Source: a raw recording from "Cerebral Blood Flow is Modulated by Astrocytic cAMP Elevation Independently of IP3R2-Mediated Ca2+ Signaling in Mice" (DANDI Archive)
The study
Astrocytes wrap the brain's blood vessels. The authors ask whether a rise in astrocyte cAMP changes vessel diameter, and whether that needs calcium release through IP3R2. In test mice, astrocytes express bPAC, a bacterial enzyme that makes cAMP under blue light.

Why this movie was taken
It is one of many recordings, not chosen for what it shows. This is a control mouse, the comparison group for bPAC mice (C57BL/6j male, 11 weeks, ketamine-xylazine anaesthesia), given blue light from 18.9 to 19.9 s. Somatosensory cortex is seen from above with a one-photon macroscope. Left: fluorescence of Pink Flamindo in astrocytes, which brightens as cAMP rises; vessels are dark and single cells are not resolved. Right: smoothed change from the first 18 s, from -12% (black) through mid-grey (none) to +12% (white). The even flash during the pulse is blue light leaking into the camera. Blood volume, movement and bleaching also change brightness; none was corrected. The excerpt runs 0 to 119.2 s in 150 frames, about 0.8 s apart, each averaging 4 raw frames. No scale is recorded; the view may be rotated or mirrored.

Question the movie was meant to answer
Without bPAC, does the brightness of the cortex or the look of its vessels change after a blue-light pulse, and if so when and where?

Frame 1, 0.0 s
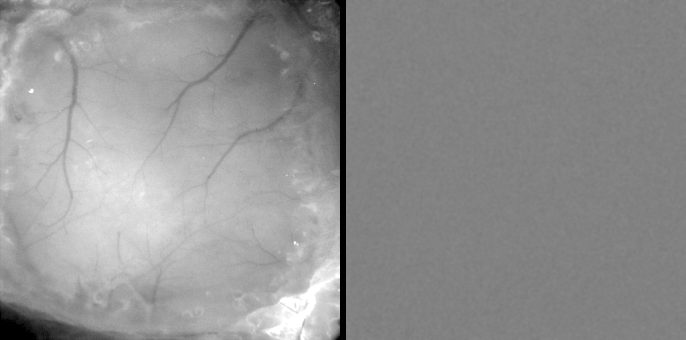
Astrocytes in this patch of somatosensory cortex fill the tissue between the vessels and wrap penetrating arterioles and capillaries with their endfeet, placing them between neurons and the vessel wall. In general, their cAMP is set by adenylyl cyclases, driven for example by noradrenaline acting on β-receptors, and by phosphodiesterases that break it down. Pink Flamindo in their cytosol reports that balance as a haze pooled over many cells. The branching surface vessels cross it as dark lines, since they carry no sensor and their haemoglobin absorbs light; arteries and veins cannot be told apart with confidence here. Dilation would therefore widen these lines, and extra blood would dim the tissue without any fall in cAMP.

The blue pulse tests what light alone does. Without bPAC, these astrocytes have no engineered way to turn it into cAMP. Other routes remain: blue light can relax arteriolar smooth muscle directly in mice without any opsin (PMC5290324), and Pink Flamindo is built on mApple (PMC5544736), whose sensors can brighten briefly under blue light with no change in their ligand (PMC11095934). Heating and spontaneous activity are also possible.

For now the cortex is at rest: the change map is almost uniformly mid-grey, with no vessel pattern or local patch. Ketamine-xylazine probably keeps noradrenergic drive low. The brighter central cortex probably reflects uneven expression or illumination, and the glaring rim is probably window-edge tissue, so neither should be read as high cAMP.

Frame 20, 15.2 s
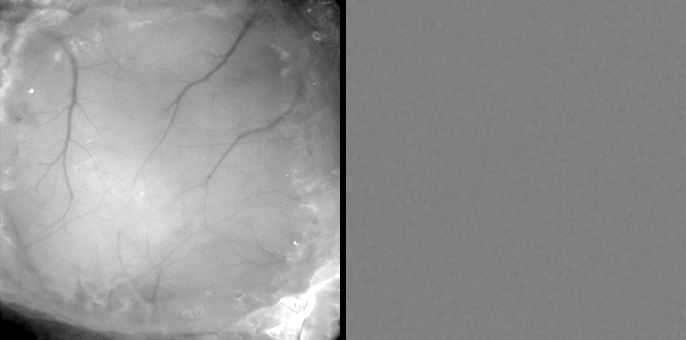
The cortex stays at rest through the 15 s before the pulse: astrocytes hold cAMP production and breakdown in apparent balance, and the surface vessels keep the same width and branching as far as this view resolves. The change map remains even mid-grey. Its average sinks by about 0.4% over the first 9 s and creeps most of the way to zero by 14 s, a slow whole-field wander several times larger than frame-to-frame flicker but with no patch, front or vessel pattern. Slow excitation-light changes or a small shift in blood volume could cause it. Because these frames form the baseline, they say nothing about how high resting cAMP is.

Slow vasomotion, roughly one cycle every 10 s in many cortical preparations, would have had time to show as vessel-shaped bands; none appears, so it is either weak under this anaesthesia or too small to detect here. From about 5 s on there is no net fall, so bleaching is not running fast enough to show over these seconds. A sizeable change after the pulse would stand out, though one of a few tenths of a percent would not.

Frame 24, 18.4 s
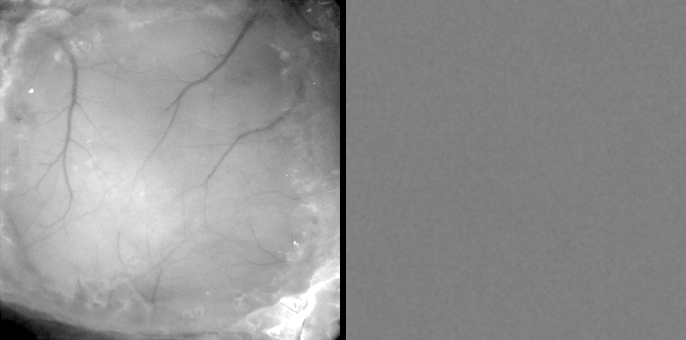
The cortex does not visibly change in the last seconds before the pulse: astrocyte Pink Flamindo stays level, and the surface vessels keep their course and apparent width. The change map remains even mid-grey with only fine flicker, and no patch or vessel outline builds from one frame to the next.

The tissue at 18.4 s lies just past the 18 s baseline window, so its match to that baseline is a small independent sign that cAMP, blood volume and focus are not drifting. Opposing changes could in principle cancel, but they would have to do so evenly across tissue and vessels, which is unlikely. The blue flash has not yet appeared, so this is the last clear look at the unstimulated state. No slow response is already under way that could later be mistaken for an effect of light, although spontaneous activity could still begin afterwards by chance.

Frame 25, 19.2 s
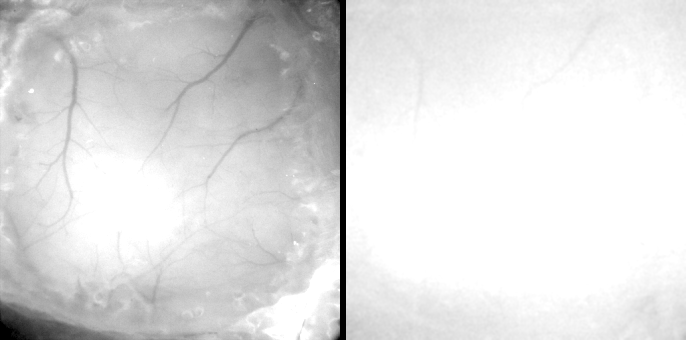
The blue pulse has reached the cortex, and the brightening is best read mainly as stray light, not an astrocyte response. Within one frame the whole field jumps, rim included, by about 9 to 15% where it can be read, and roughly half of the change map exceeds its +12% limit. Speed alone would not rule out cAMP, since under the same pulse a bPAC mouse in this dataset is already more than 10% brighter within a second. What argues against it is that these cells lack the enzyme, and that the rim and vessels jump too; natural astrocyte cAMP responses to noradrenaline need stimulation lasting about 10 s (PMC6981284). The stronger central band probably follows the beam and tissue scattering. Blue-excited autofluorescence, or a brief brightening of the sensor's mApple fluorophore, could add to it.

The larger surface vessels show faintly as lines that brighten less than the tissue around them, probably because haemoglobin absorbs blue light. Dilation could also leave dark vessel outlines, but the vessels keep the same course and apparent width where they remain readable.

The flash hides any small change in cAMP or blood volume. Heating, or light-induced switching of the sensor, can be judged only from what persists after the pulse.

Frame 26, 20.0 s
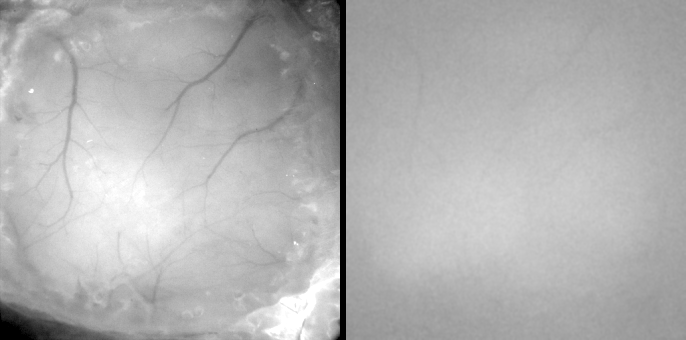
The cortex loses most of its extra brightness within one frame, far faster than astrocytes clear cAMP: in a bPAC mouse given the same pulse, the rise stays above 11% for more than 15 s. This supports the reading that most of the jump was stray blue light.

A rise of about 5% on average remains, from roughly 2% near the edges to over 7% in the lower-central cortex, with faint dark traces along the larger vessels. The pulse ends at about 19.9 s and each frame pools about 0.8 s, so this image probably includes its last moments. Leaked light alone, however, should leave the same share of the flash everywhere. Instead about 30% survives toward the dimmer margins and about 45% in the brighter tissue, so something that outlasts the light is probably mixed in. A brief light-induced brightening of Pink Flamindo's mApple fluorophore would do this, since it would follow the beam and the sensor together; a lingering glow of other tissue fluorophores could too. A small cAMP rise cannot yet be excluded.

The surface vessels keep the same course and apparent width, so no dilation or constriction is resolved. Pure leakage should be gone in the next frame; light-switched sensor should fade over a second or so, and a growing signal would need another explanation.

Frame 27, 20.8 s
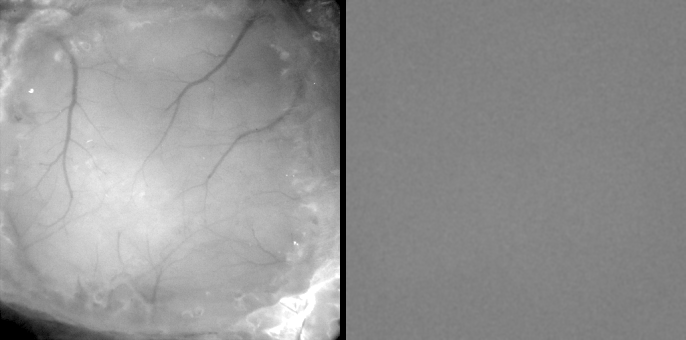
The cortex is nearly back at its resting level about 1 s after the pulse, but a small light-driven glow is still fading. The field averages about 0.2% above baseline, and the most strongly lit cortex stands about 0.5% above the most weakly lit, in the same lower-central band as the flash. Leaked light should already be gone. The remnant fits Pink Flamindo molecules still relaxing from blue-light switching: the sensor is built on mApple (PMC5544736), and another mApple-based sensor relaxes from blue-light brightening over about 0.5 s in the brain (PMC11095934). In the same mouse, a 3 s pulse leaves a larger remnant that fades in the same way, as expected if exposure builds it up. A slow glow from tissue autofluorescence or optics is not excluded.

A cAMP response is unlikely to explain it. By this time a bPAC mouse given the same pulse is about 11% brighter and still climbing slightly, whereas this signal is tiny and falling. The surface vessels keep their course and apparent width, and no clear vessel outline remains in the map.

Vessel responses in cortex generally take a second or more to develop, so a delayed response to light or heating, or a spontaneous event, could still follow.

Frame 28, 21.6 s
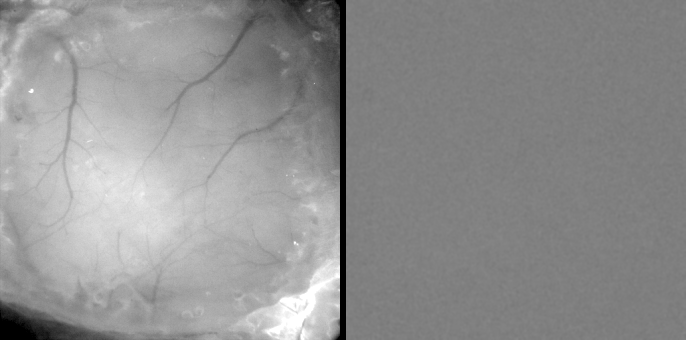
The cortex settles further toward rest about 1.7 s after the pulse, and its astrocytes show no sign of a building cAMP rise. The field average returns to baseline, and the extra brightness of the most strongly lit cortex shrinks to about 0.2%, less than half its size a frame earlier. That drop continues the fading glow, most simply blue-light-switched sensor relaxing, and should not be read as falling cAMP. A cAMP response started by the light would be expected to hold or climb instead, as it does in a bPAC mouse given the same pulse.

The surface vessels keep their course and apparent width, and no vessel outline appears in the map. Any fast dilation, from heating or from direct relaxation of arteriolar smooth muscle by light, is therefore too small to resolve here, while slower vascular or astrocyte responses remain possible.

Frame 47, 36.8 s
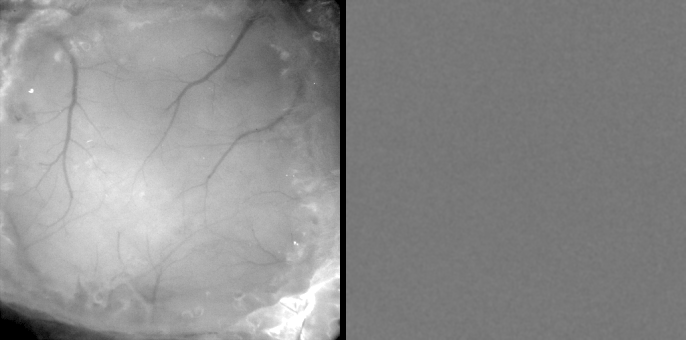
The cortex shows no response to the light resembling a cAMP rise for 17 s after the pulse; a bPAC mouse given the same pulse is still about 11% brighter at this point. The fading glow over the most strongly lit tissue is lost in flicker by about 25 s. Meanwhile the Pink Flamindo signal sinks slowly across the field, to about 0.7% below baseline.

The decline is almost equally deep across tissue, vessels and rim, with no front or focus. That evenness favours a slow fall in excitation light, sensor bleaching or a field-wide gain in blood. At this pace the signal should have lost about 0.5% between 5 and 18 s, but it did not fall, so bleaching at a constant rate is not enough by itself. The decline becomes visible only after the pulse. Slow unprompted wander of a few tenths of a percent also occurred in the baseline, so this recording cannot say whether the light started it. A slight fall in astrocyte cAMP is possible, but would probably be less uniform.

Blue light can dilate arterioles in ketamine-xylazine-anaesthetised mice without any opsin (PMC5290324). Here the large surface vessels keep their course and their apparent width to within about 1%, and no vessel outlines appear in the map, so no such dilation is resolved.

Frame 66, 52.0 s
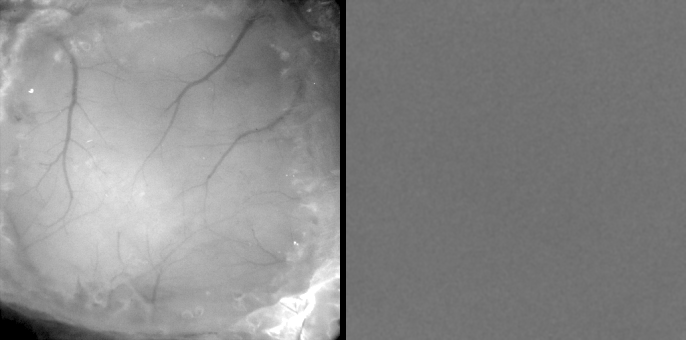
The cortex still shows no delayed response 32 s after the pulse: the astrocytes give no net Pink Flamindo rise, and the surface vessels keep their course and apparent width, with no vessel outline visible in the single-frame change map. The slow dimming seen by 36.8 s continues, taking the signal to about 1.3% below baseline without a rebound or travelling front.

That course makes a transient cAMP or blood-flow response to the pulse less likely, since either would normally peak and then recover. The loss is nearly even across tissue, vessels and rim, which fits falling excitation light or sensor bleaching, though steady bleaching alone would not explain why the baseline held level. The central cortex is darker than the edges by about 0.2%, too little to read for its cause. A slow rise in capillary blood volume or fall in resting astrocyte cAMP, for instance as anaesthesia shifts, is not excluded, and a very small cAMP rise could be masked by the drift.

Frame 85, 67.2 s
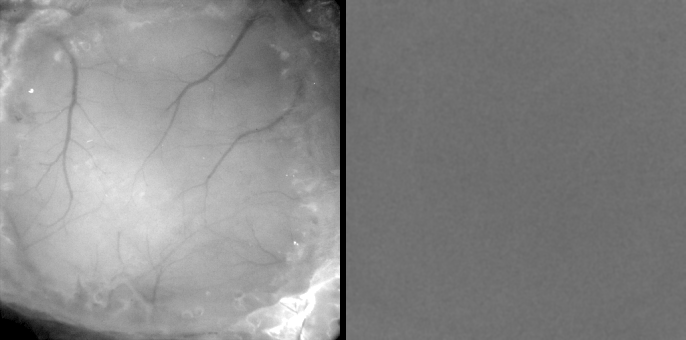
The cortex still shows no delayed response 47 s after the pulse. Its astrocytes give no net Pink Flamindo rise, and the surface vessels keep their course and apparent width. The main trend is the same slow dimming, which deepens by a few tenths of a percent to roughly 1.5% below baseline, without a front or recovery.

This is now longer than most light-evoked blood-flow changes would be expected to last, so the continuing one-way decline further favours a slow loss of excitation or sensor signal. A slow shift in blood volume or resting astrocyte cAMP remains possible, and the brightness alone cannot separate these.

The large surface vessels have begun to dim slightly less than the tissue beside them, leaving very faint lighter traces, clearest along the left-hand vessel. The difference is only 0.1 to 0.2% and shows best when several seconds are pooled. The tissue has not shifted measurably, and the traces run along the vessel centres instead of pairing light and dark edges, so movement is an unlikely cause. A vessel carries less sensor and more constant background light, so a fall in sensor light would touch it less; slight constriction or less absorbing blood could look the same.

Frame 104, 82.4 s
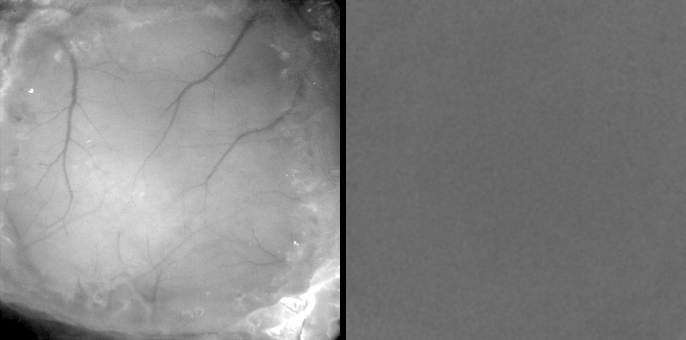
The cortex shows no delayed response up to 62 s after the pulse. Its astrocytes give no net Pink Flamindo rise, and the surface vessels keep their course and apparent width. The slow dimming simply continues, from about 1.5% to roughly 2% below baseline, with no front or recovery.

The central tissue is slightly darker in the change map than the outer cortex, by about 0.3%, making the hint at 52.0 s more credible. Across the field, brighter places tend to lose a larger share of their light, as expected when falling sensor light sits on a constant background, whether from bleaching or weaker excitation. The match is loose, since the darkest patch is not centred on the brightest cortex, so a slow gain in capillary blood or a fall in resting astrocyte cAMP could contribute.

The faint lighter traces along the large surface vessels persist at about the same size as at 67.2 s. They may follow the same rule, because vessels are dim, so they are not evidence of a diameter change.

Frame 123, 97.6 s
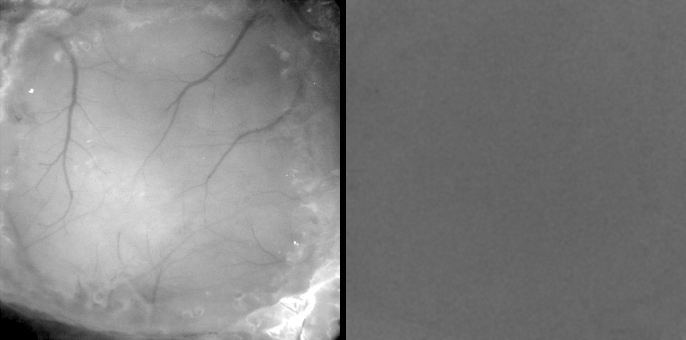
The cortex still shows no response to the blue light up to 78 s after the pulse. Its astrocytes give no net Pink Flamindo rise, and the surface vessels keep their course and apparent width. The field does not dim smoothly, however: from about 85 s it drops by roughly 0.5% to 2.5% below baseline near 90 s, then recovers about half of that by 93 s, ending the interval near 2.3%.

This dip is well above flicker but has no focus, front or vessel pattern, and the dark rim takes part. A brief fall in excitation light would fit that evenness best; a passing rise in blood volume or a field-wide dip in cAMP is not excluded, though either would probably show some structure. Coming more than a minute after the pulse, it cannot be tied to the light.

Apart from the dip, the slow decline continues with no sign of recovery to baseline. The centre remains about 0.3% darker than the outer cortex, and the faint lighter traces along the large vessels persist, so neither yet separates loss of sensor light from a slow change in blood volume or resting cAMP.

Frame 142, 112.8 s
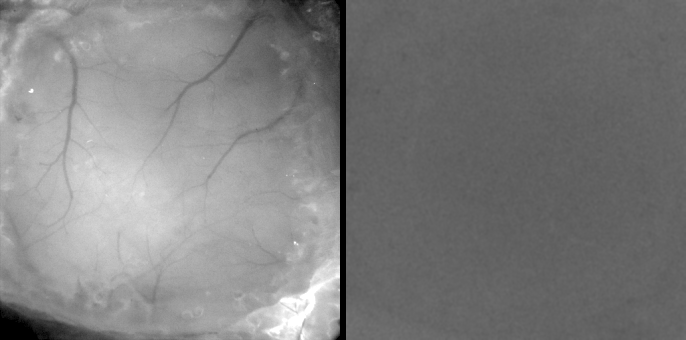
The cortex shows no response to the blue light up to 93 s after the pulse: its astrocytes give no net Pink Flamindo rise, and the slow dimming adds a few tenths of a percent, to roughly 2.7% below baseline, with no front or lasting recovery. The centre stays slightly darker than the outer cortex, as before.

The large surface vessels keep their lighter traces in the change map, meaning they have dimmed less than their surroundings. Along the left-hand vessel the difference is about 0.2%; single frames show it only at times, but it is steady when several seconds are pooled. A loss of sensor light or excitation would produce it, since sensor contributes less of the light over a vessel and a constant background more. The vessels' apparent width is at most about 1% below its starting value. That is too small to tell a slight constriction from the effect of the same uneven dimming, and a change this late and gradual cannot be tied to the pulse.

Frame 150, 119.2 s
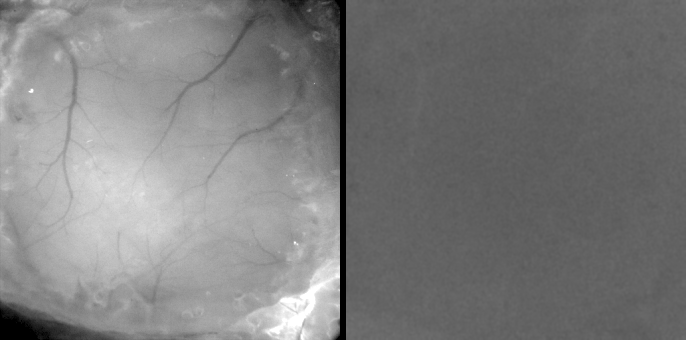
The cortex ends the recording, 99 s after the pulse, without a response that can be tied to the blue light. Its astrocytes show no net Pink Flamindo rise, and the slow dimming continues, more gently than at first, to about 2.8% below baseline, with the centre still slightly darker.

The lighter traces now mark three large surface vessels, most clearly the left-hand one, where the difference is about 0.25%. They are real but very small. Vessels are dim, and dim places throughout the field have lost a smaller share of their light, so loss of sensor light over a constant background would spare them in this way. The vessels' apparent width ends about 1% below its start, too little to separate slight constriction or less absorbing blood from that effect.

Without bPAC, then, the clear light-locked changes are the flash itself, best read mainly as leaked light, and a small glow that faded within a few seconds, best read as light-switched sensor. The drift warns that small, slow changes in cAMP or blood volume cannot be excluded here.

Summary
Astrocytes fill the cortex between vessels and wrap penetrating arterioles and capillaries with endfeet. Their cAMP reflects adenylyl cyclase against phosphodiesterase activity, and Pink Flamindo reports that balance pooled over many cells. Blood adds its own signal by absorbing light. From 0 to 18.4 s the cortex was at rest, with only a slow wander of a few tenths of a percent and no cAMP wave, patch or vessel change. At 19.2 s the whole field jumped by about 9 to 15%, rim included, as expected for leaked blue light. About 5% remained at 20.0 s. A remnant in the flash's layout, about 0.5% at 20.8 s and 0.2% at 21.6 s, faded by about 25 s; Pink Flamindo's mApple fluorophore (PMC5544736) relaxing from blue-light switching is the likeliest cause. No delayed rise followed. Instead, the signal sank by about 0.7% at 36.8 s, 2% at 82.4 s and 2.8% at 119.2 s, slightly more in the centre, with a brief whole-field dip from 85 to 93 s. Falling excitation light or loss of sensor signal are likely contributors. The surface vessels kept their course, and their apparent width to within about 1%, while gaining faint lighter traces in the change map from about 65 s.

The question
The movie answers partly. The clear light-locked changes are the field-wide flash and its small remnant, neither of which behaves like cAMP: a bPAC mouse given the same pulse is about 11% brighter at 20.8 s and stays so beyond 35 s. No later brightening and no resolved dilation or constriction appears, as the frames at 36.8 and 82.4 s show. The cortex does dim across the field, to 2.8% below baseline at 119.2 s, without a front or recovery. The signal did not fall from 5 to 18 s, so the decline is seen only after the pulse and constant bleaching does not fully explain it. Two other 1 s controls behave similarly, but after a 3 s pulse in this same mouse the decline waits until about 45 s, which argues against a simple effect of the light. The flash hides events during the pulse, and calibre changes near 1% or below would escape this view.

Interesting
1. The flash leaves a glow that outlasts the light by a few seconds (20.8 to 24 s), and a 3 s pulse in the same mouse leaves a larger one. Other mApple sensors brighten under blue light without ligand (PMC11095934), so early bPAC signals may carry a small artefact of this kind. Lingering autofluorescence is the main alternative. A cAMP-insensitive version of the sensor, with and without blue light, would test it.

2. The dimming is deeper in brighter, central cortex and shallower along three large vessels (67.2 to 119.2 s). A constant background under falling sensor light would give both patterns, though the match is loose; a slow gain in capillary blood, a fall in resting cAMP or slight constriction could contribute. Recordings without a pulse, haemoglobin reflectance imaging and two-photon diameter scans would separate these.

3. No spontaneous cAMP patch or vasomotion-like band stands out. An awake recording of this same mouse swings by more than 1% across the field, so anaesthesia probably quietens the cortex. Xylazine, an α2-adrenergic agonist, may do so by suppressing noradrenaline release and so astrocyte cAMP, but awake movement and blood flow also change brightness. Confidence in this cause is low. Giving an α2 antagonist would test it.

